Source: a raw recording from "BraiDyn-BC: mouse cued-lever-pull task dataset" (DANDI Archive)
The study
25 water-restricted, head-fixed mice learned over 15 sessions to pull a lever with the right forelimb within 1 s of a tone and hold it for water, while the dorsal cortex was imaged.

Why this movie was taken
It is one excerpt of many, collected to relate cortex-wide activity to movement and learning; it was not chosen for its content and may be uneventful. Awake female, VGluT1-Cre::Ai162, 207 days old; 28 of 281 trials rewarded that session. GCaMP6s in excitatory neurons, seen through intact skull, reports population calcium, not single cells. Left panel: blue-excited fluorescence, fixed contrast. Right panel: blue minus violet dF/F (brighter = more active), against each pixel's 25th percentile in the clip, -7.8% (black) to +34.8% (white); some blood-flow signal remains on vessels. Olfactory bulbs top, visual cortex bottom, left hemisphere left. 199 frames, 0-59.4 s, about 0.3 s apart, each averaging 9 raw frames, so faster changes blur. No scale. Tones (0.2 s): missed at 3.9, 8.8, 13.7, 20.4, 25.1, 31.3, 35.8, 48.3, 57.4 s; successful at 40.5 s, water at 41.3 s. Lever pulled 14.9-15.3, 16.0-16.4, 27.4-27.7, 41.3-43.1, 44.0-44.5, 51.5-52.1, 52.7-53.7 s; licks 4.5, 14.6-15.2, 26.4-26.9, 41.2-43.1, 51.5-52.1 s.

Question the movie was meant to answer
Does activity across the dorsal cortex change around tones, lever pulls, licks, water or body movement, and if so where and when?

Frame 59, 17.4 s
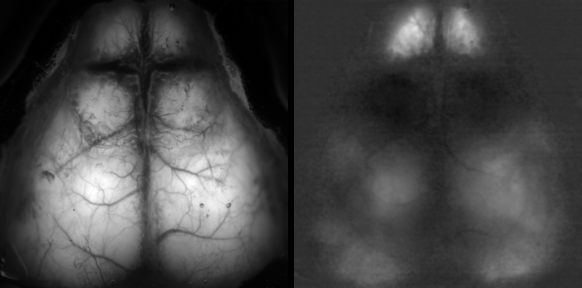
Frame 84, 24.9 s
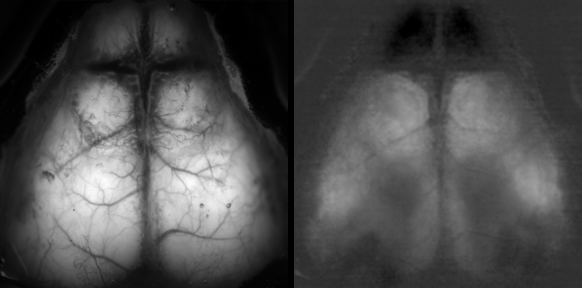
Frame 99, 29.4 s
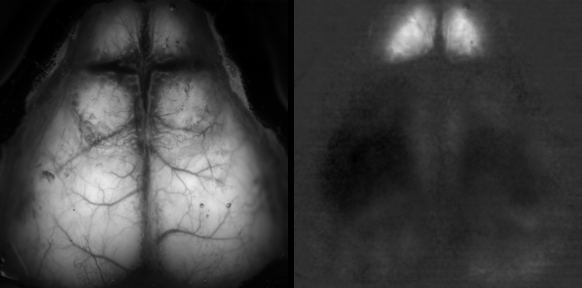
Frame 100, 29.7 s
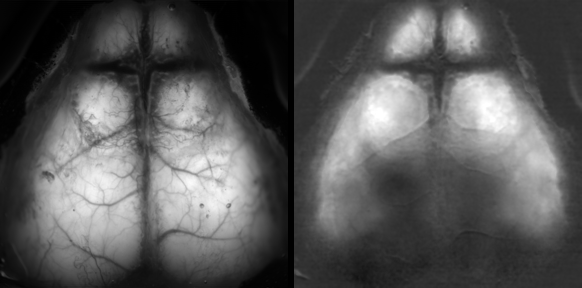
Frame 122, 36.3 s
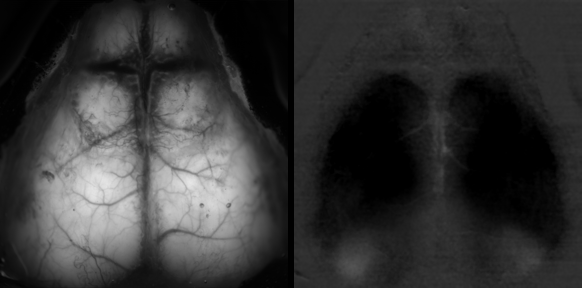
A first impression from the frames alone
The tones followed by a pull within about 1.2 s both met a posterior-high, frontal-low cortex. Seen: before the rewarded tone (40.5 s; pull 41.3 s), visual cortex is bright on both sides while frontal and somatosensory cortex are low (40.2-40.5 s). The 13.7 s tone was scored missed, but a lick followed at 14.6 s and a pull at 14.9 s, about 1.2 s after tone onset and so perhaps a late response; it too came just after a visual-retrosplenial surge (13.2-13.5 s). The 3.9 s tone, with visual cortex rising and frontal cortex below baseline, drew a lick at 4.5 s. The pull at 51.5 s follows a visual flash at 51.3 s. Tones at 8.8, 35.8 and 48.3 s, landing on frontal bursts, collapse or a burst tail, drew no lick or pull. The notes treat visual flashes and missed tones separately and do not ask whether pre-tone layout predicts responding. Inference: a posterior-dominated state may mark alertness, or movement already under way. Counterexamples: posterior cortex was modestly active before the ignored 20.4 s tone, the 25.1 s tone met frontal activity and was followed by a lick at 26.4 s, and the 36.9 s flash led to no action.

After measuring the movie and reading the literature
Visual-cortex flash before answered tones: probably coincidence
In one minute of recording, the only two tones of ten that were followed closely by a lever pull each came just after the back of the mouse's cortex lit up while the front was quiet, but the pattern did not predict pulling in four other clips and is probably chance or a passing change in alertness.

The test this claim needs, all 281 trials with pupil, face and fine movement data, cannot be run here; the tests that can be run outside this clip came out against it.

Seen. Of ten tones, one was answered in time and one drew a pull about 1.2 s after onset. These 2 of 2 had the highest visual-minus-frontal/somatosensory index of the ten, +18.2 and +15.1% dF/F in the last 0.6 s before the tone. The flash at 40.2 s fills visual cortex on both sides, reaches retrosplenial cortex and has faded before the pull. It is about +20% in raw blue light; the ranking holds without violet subtraction and in 100 of 100 region shifts. Display, projection or subtraction therefore did not make it. Averaging nine frames blurs timing, and the choice of a one-minute excerpt with two answered tones could by itself give such a match.

Weakness within the clip. With 2 of 10 the smallest possible p is 0.022, which is what is found; the scored hit alone gives 0.10. Labels were set after looking. Ranks slip to 3 and 1 when the window moves 0.3 s earlier, and 7 and 2 at 0.6 s. One of three strong flashes led to no action. The 51.3 s flash is not frontal-low and shares its frame with the pull. None of five pulls not tied to a tone followed an index above the 66th percentile.

Other movies. Two can test it, and 0 of 2 agree: differences -0.18 and -0.02, stratified p 0.66. Over 20 tones in four task clips, answered tones tended to have the lower index (AUC 0.36). These clips hold few missed tones among responsive mice, and come from other animals, so an effect private to this mouse survives; its single day-13 tone, answered at the 93rd percentile, fits but tests nothing. At rest the same mouse is often posterior-high without pulling.

Judgement. Chance alignment is likeliest (65%); then arousal or fine movement driving both (20%), since the source paper says visual and retrosplenial traces follow the pupil. Frontal bursts blocking answers is weaker (9%): the 31.3 s tone met a quiet frontal cortex and was ignored. Cause and mechanism are untested.

Literature. That cortical state at cue time predicts responding is already in print: a preprint abstract reports it for mouse lever pulls (PMC13738511), and a visual task shows it as global power (PMC7758730). Only the specific posterior-minus-frontal layout would be new, and it is not supported beyond these two tones.

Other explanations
1. Passing arousal or fine movement of eye, face or body raises visual/retrosplenial signal and, separately, the chance of answering; about 20%. For: the source paper says VISp and RSPagl traces closely match pupil dilation. Against: load in the 2 s bin holding the second before each tone was 0.7 and 1.0, unremarkable. Untested: pupil, whisking, blinks; 2 s bins cannot exclude a twitch.

2. Frontal/lateral bursts mark a disengaged state that blocks answers, so frontal-low matters, not posterior-high; about 9%. For: frontal was 9.3-13.5 before 5 of 7 tones without a pull within 1.2 s or a lick within 1 s, and below 0 before 13.7, 40.5 and 3.9 s. Against: the ignored 31.3 s tone met frontal -1.2; the 25.1 s tone with frontal 13.0 was followed by a lick 1.3 s later; frontal variability over 3 s does not separate the tones.

3. A posterior-dominated state that itself makes the mouse ready to answer; about 5%. Against: other movies and self-paced pulls. No causal test exists in these data.

4. Artefact of motion, blood flow, display or averaging; about 1%. Frame 135 has faint embossed edges, but the flash is area-shaped, bilateral and about +20% in raw blue light.

5. Movement already under way at the flash: not excluded at 51.3 s; less likely at 13.2 and 40.2 s, where the peak frame ended 1.1 and 0.7 s before the first lick.

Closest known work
Nearest: PMC13738511, preprint, opened, only its abstract is available (PMC13746218 is the same work). Same: spontaneous cortex-wide activity when a randomly timed cue arrives predicts whether a mouse pulls the lever. Differs or unknown: uses the phase of a rotational mode; the abstract does not say which dataset or which areas are high.

PMC7758730, opened in passages. Same: widefield state before the stimulus differs between Choice and Miss. Differs: global 3-6 Hz power in a visual task, with mean fluorescence slightly lower before Choice. Our 3.3 frames/s cannot measure that band.

PMC9671502, opened in passages. Same: low motor cortex before lever pulls. Differs: self-initiated pulls, over seconds, visual cortex decoded latest.

PMC12307678, opened: visual and retrosplenial traces follow the pupil.

Seen as search results only: PMC5883328 (arousal effects depend on sensory area), PMC6510533 (ongoing bilateral fluctuations).

Left as new: only the specific visual-minus-frontal version, which these clips do not support.

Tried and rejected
Saturation, violet subtraction, image motion and region placement as sources of the flash or its ranking: rejected. Other outcome labels, windows and 21 contrasts: ranking kept for windows up to 0.9 s, weaker beyond. Frontal variability over 3 s and load as predictors: do not separate the tones. Fate of strong flashes (index above 1.8 SD): an act began within 1.6 s of flash onset after 2 of 3 (main), 1 of 5 (other2) and 2 of 3 (other3), against base rates of 0.23, 0.27 and 0.47: too few to judge, and leaning for the idea in the main movie. A literature search for visual/retrosplenial flashes with eye movement in awake mice gave no direct match.

